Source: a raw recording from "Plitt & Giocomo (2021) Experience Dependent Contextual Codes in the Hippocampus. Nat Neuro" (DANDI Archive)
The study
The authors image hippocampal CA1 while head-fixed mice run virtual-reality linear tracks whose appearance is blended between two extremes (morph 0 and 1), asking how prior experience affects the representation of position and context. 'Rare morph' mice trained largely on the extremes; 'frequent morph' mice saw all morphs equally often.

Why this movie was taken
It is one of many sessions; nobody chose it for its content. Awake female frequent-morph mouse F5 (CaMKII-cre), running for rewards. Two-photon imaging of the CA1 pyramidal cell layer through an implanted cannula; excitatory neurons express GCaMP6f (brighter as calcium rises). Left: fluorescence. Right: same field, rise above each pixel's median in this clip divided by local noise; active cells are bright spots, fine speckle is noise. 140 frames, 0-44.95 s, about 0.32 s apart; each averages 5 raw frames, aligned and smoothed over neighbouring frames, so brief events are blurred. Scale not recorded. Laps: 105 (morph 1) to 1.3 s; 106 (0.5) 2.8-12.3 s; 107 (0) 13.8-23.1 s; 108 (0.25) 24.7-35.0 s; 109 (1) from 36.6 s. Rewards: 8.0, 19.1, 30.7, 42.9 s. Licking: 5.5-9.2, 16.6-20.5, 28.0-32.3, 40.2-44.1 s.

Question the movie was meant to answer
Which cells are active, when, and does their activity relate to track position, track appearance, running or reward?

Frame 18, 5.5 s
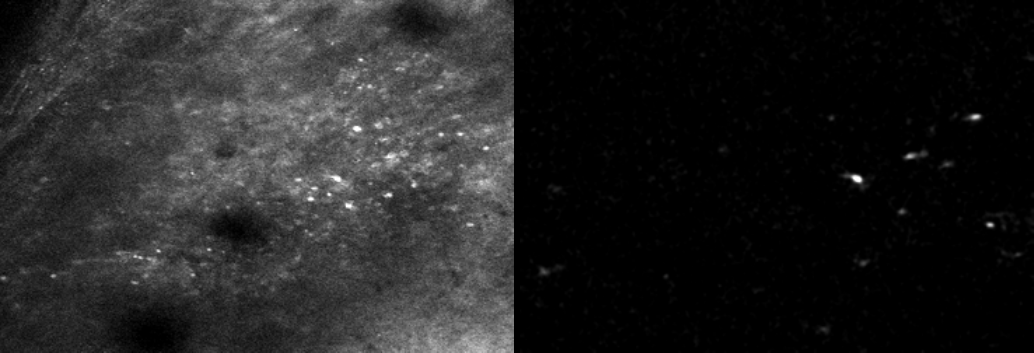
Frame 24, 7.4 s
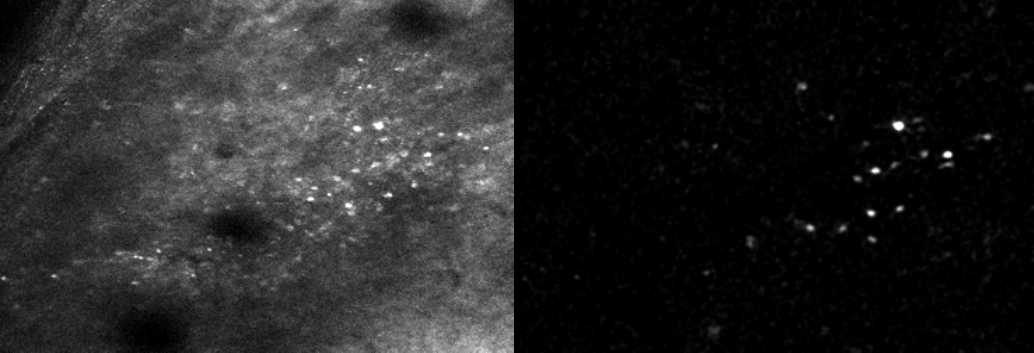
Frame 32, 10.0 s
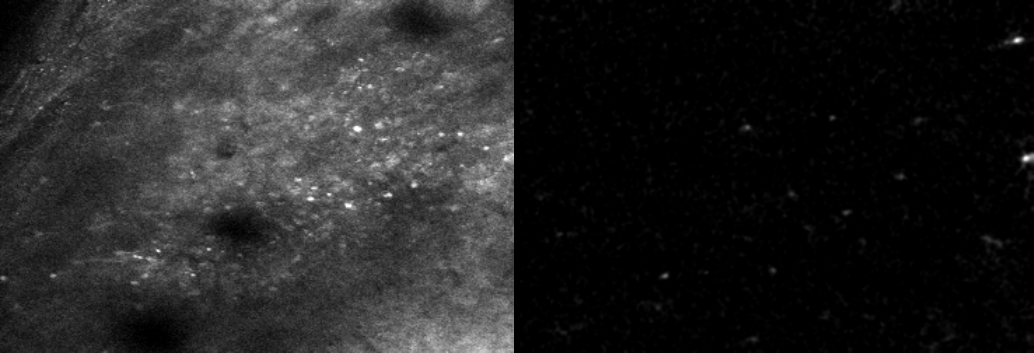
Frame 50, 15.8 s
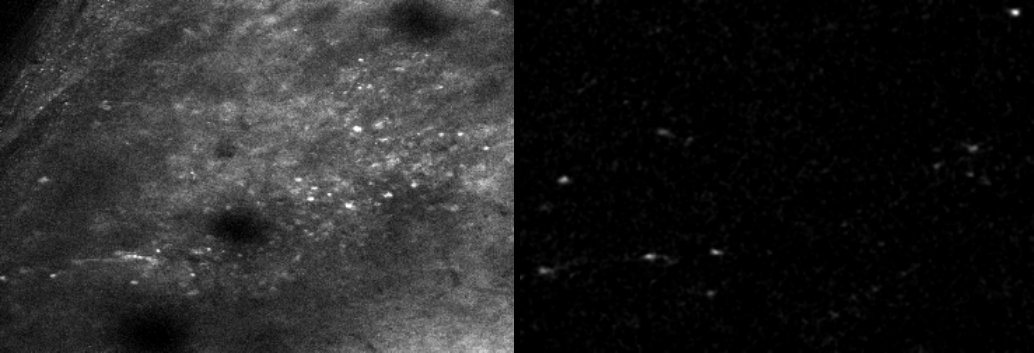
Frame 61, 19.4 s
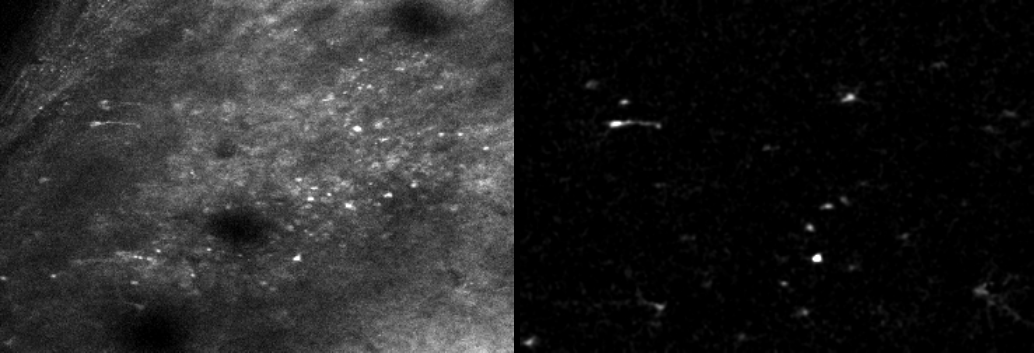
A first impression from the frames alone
Same cell, same place field, but dendrites light up and firing outlasts reward on one lap only. Seen: near reward on lap 106 (7.4 s) this soma is bright and round, with no clear processes, and is dark by 8.7 s. At nearly the same position on lap 108 it fills several radiating processes (29.1-29.4 s). Its soma then stays visible through reward and slowing and strengthens again at 33.3-33.6 s. At 30.7 s the soma is still intense without processes, so a bright soma does not by itself produce the halo. Known from other work: dendritic recruitment in place fields varies between traversals, and plateau potentials can change fields within one lap. Inference: a plateau-like event may have lengthened this lap's firing. Lap 109 does not show the field, but its appearance differs.

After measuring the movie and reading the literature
Dendrites glow in one neuron's strongest bursts
A mouse memory neuron lit its branches clearly on the lap when its body responded about twice as strongly, and the branches dimmed before the body, so the halo can be accounted for by how hard and how recently the cell fired, although a special dendritic event cannot be tested with these data.

What cannot be tested comes first: whether a plateau potential occurred, and whether it changed the field. There is no voltage, no unsmoothed recording, and no later lap of similar appearance.

Seen: around 250-300 cm one CA1 neuron fires on two laps. On lap 108 it sprouts thin processes, about 3,000 units above surrounding tissue, with no sign of motion or focus change. On lap 106 the processes are faint but measurable. Both somata are clipped in the display; in unclipped rim pixels lap 108 is about twice lap 106. Lap 106 was not dark by 8.7 s, and its signal too outlasts reward.

The bright soma without a halo at 30.7 s is the falling phase: this cell's processes stand at 0.15 of peak when its rim has fallen to half, against 0.44 on the rise. The same order holds in 59 of 89 events across six movies, and in 39 of 44 strong, soma-dominated events, a subset chosen afterwards. It is common, not universal.

Firing was not simply lengthened. Drive subsides near reward; at 33.3 s the same soma produces a separate transient about 100 cm further on.

A model fitted to lap 108 alone, including the frame smoothing, predicts the processes of lap 106 (771 v 771) and of the late event (259 v 276) with a 2.5-power dependence on somatic drive. Without modelling the smoothing, the best-fitting power is 1.5, and that version over-predicts both. So one supralinear rule is sufficient, but not proven, and it does not name a mechanism: indicator nonlinearity, backpropagating bursts and dendritic spikes all qualify (inference).

In rec_15970316 very probably the same cell shows its halo again (r=0.82; next best of about 106 other events 0.67), near the end of a fast lap, away from that lap's reward. Peak process-to-rim ratio matches lap 108 (0.41 v 0.43). Against my reading, processes there are relatively strongest at onset (0.68), as a dendrite-led event could show, and lap 108 carries 1.4-2 times lap 106's process signal per rim unit on the rise. I therefore raise the plateau rival to about 30% and hold the ordinary account at 65%; lengthening stays at about 5%.

The nearest opened paper, PMC13475495, already describes large global somatodendritic events with faster dendritic decay, in CA3. PMC12483510 warns that somatic calcium cannot identify plateaus. The source paper could not be read. What remains is one clear example in one cell.

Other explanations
A. Plateau or other global dendritic spike on lap 108, about 30%. For: 1 of 2 crossings with whole-arbor halo, rising-limb excess, onset-led processes in the second session. Against: held-out events fit one supralinear relation; main drive subsides within about 0.7 s after reward. A supralinear relation can itself include dendritic spikes, so A and the preferred account overlap.
A2. That such an event LENGTHENED this lap's firing, about 5%: the late signal is a separate transient about 100 cm on, one lap only.
B. Focus/motion: neighbour and alignment steady. <3%.
C. Overlapping neighbour for the 33 s signal: centroid and image match. <5%; likely for the 0 s residual.
D. Strictly constant process/soma ratio (reader's refutation): fails, 0.42-0.67 relative drop; linear model over-predicts twofold or more.
E. Morph (0.5 v 0.25) or other lap difference explains burst size: running speed about 30 cm/s in both; one crossing each, cannot tell.

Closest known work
Nearest opened: PMC13475495 (passages), CA3 soma and dendrites in virtual reality. Same: large events fill the arbor, appear in basal dendrites, decay faster in dendrite (halfwidth about 2.4 s) than soma (about 5.6 s); proximal dendrites track the soma; nonlinear Ca reporting of backpropagating spikes noted. Differs: CA3, GCaMP8s, dedicated dendritic imaging, many events.
PMC12483510 (passages): CA1; large somatic transients do not always make fields, and somatic imaging cannot identify plateaus. No dendrites.
PMC8776257 (passages): natural plateaus reshape existing CA1 fields, intracellular voltage.
Not open: Sheffield & Dombeck 2015 PMC4289090, Sheffield 2017 PMC5642299, PMC9667905; probably the closest CA1 work, known only by title and by PMC13475495's statement that global plateaus were associated with field prevalence and stability.
Left as new: only the particular example, one cell seen with its halo in two sessions.

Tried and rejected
Linear scaling: over-predicts held-out events. Motion/focus: rejected. Neighbour for the 33 s event: rejected. Branch-specific recruitment: not supported for two branches; third (13 px) too small. Lap-105 tail as a third crossing: rejected. First population ratio test (median 0.82 of 32, 25% at or below 0.67) used masks set at each cell's largest event and overlapping detections; context only. Hysteresis was rerun with detections 15 px apart. The 39-of-44 subset was chosen after seeing 59 of 89. Could not be run: unsmoothed raw traces, all traversals in the session, later same-morph laps, voltage.
Could processing have made it? 5-frame averaging and 1-2-1 smoothing blur onset and inflate rising-limb ratios; display clipping hides the soma difference; the right panel's noise scaling and fixed contrast exaggerate present/absent. None creates branches, which are in the left panel too. The 45 s excerpt limits it to two crossings. Traces were decoded from 8-bit frames, not raw counts.

